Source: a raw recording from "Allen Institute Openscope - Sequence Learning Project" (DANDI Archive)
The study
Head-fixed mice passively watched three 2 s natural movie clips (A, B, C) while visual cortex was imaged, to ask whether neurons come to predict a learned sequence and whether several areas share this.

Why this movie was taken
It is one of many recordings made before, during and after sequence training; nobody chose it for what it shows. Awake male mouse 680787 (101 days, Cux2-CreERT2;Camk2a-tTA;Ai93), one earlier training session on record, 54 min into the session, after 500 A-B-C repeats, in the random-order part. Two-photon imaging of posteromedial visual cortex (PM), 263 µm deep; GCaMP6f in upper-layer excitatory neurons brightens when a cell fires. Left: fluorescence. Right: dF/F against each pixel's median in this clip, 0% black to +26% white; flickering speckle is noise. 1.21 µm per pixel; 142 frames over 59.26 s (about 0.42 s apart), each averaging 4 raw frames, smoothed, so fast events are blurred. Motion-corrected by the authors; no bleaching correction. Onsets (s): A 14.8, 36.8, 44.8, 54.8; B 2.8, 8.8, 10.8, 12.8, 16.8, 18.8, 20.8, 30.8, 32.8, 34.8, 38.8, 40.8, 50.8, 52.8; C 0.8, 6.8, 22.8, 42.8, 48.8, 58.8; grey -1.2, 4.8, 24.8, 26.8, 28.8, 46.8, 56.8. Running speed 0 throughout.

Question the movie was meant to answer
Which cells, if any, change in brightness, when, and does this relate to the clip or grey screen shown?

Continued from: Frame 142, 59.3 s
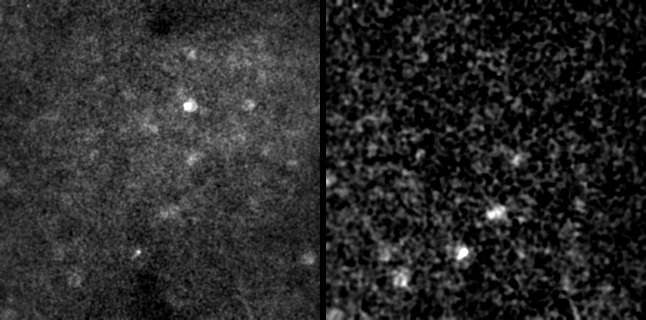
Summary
PM's upper-layer excitatory neurons fire sparsely. A few somata load with calcium at a time, and GCaMP6f usually dims within about a second. Quiet at 0.0 s gave way to staggered bursts during B. A small upper-left soma peaked 0.9 to 1.2 s into ten of the fourteen B showings (3.8 to 39.9 s), rose weakly in one more (35.3 s), then skipped the last three. A soma below the centre rose just after seven B endings (5.0, 10.9, 21.0, 32.8, 34.9, 37.0, 40.8 s), whatever followed. The neuron right of the brightest cell fired in bouts (18.9–22.3, 33.6–37.4, 42.0–45.4 s), begun in B but at scattered moments, the last running on through C. During A, two small somata rose together 1.1 to 1.6 s after onset each time, clearly only at 46.2 s. PM also fired in grey: a soma burst at 28.6–29.4 s and three cells at 57.2 s. A field-wide signal, probably neuropil, was lower on average in grey but fluctuated in clips and grey alike.

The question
Yes for a few cells. The small upper-left soma follows a moment about 1 s into B far more reliably than shuffled clip labels would allow; its only notable rise outside B was weak (46.7–47.1 s). The patches seen near it in grey are another cell. The soma below the centre is a weaker candidate for B's closing scene, at half its endings. The neuron right of the brightest cell is active mostly in B but not at a fixed time. The A pair is only suggestive, with four showings. No cell is convincingly tuned to C: the patches at 1.7 and 59.3 s are different cells. The 28.6–29.4 s burst fits spontaneous activity. The movie cannot test sequence prediction.

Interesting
1. The B cell keeps its timing but changes in size and finally falls silent. V1 responses to natural movies also hold their timing while their gain varies (PMC8397750). Adaptation or internal state could do this here, or responses may have shrunk below detection. I am sure of the timing, not of the cause. In another recording of this field nine days later, what appears to be the same spot rises more weakly and also outside B. Hundreds of repeats, sorted by pupil size and preceding clip, would test this.

2. The field-wide signal surges in unchanging grey (28.6, 48.3 s) although the mouse is not running. The dark vessels rise only about a third as much as the brightest tissue, in grey as in clips, so evenly added light is at most a minor part; resting cells do not shift sideways. Arousal changing shared input is my guess. Pupil video, depth-motion traces and a calcium-insensitive red marker would test it.

3. The brightest soma stays bright throughout with only one clear rise, a single-frame ring of about 15% at 23.5 s, 0.7 s into C. It may hold excess indicator or raised resting calcium, yet it can respond: in the recording nine days later, what appears to be the same soma brightens strongly about 1 s into some showings of C. Whether training or day-to-day drift changed it would need many C repeats across days.

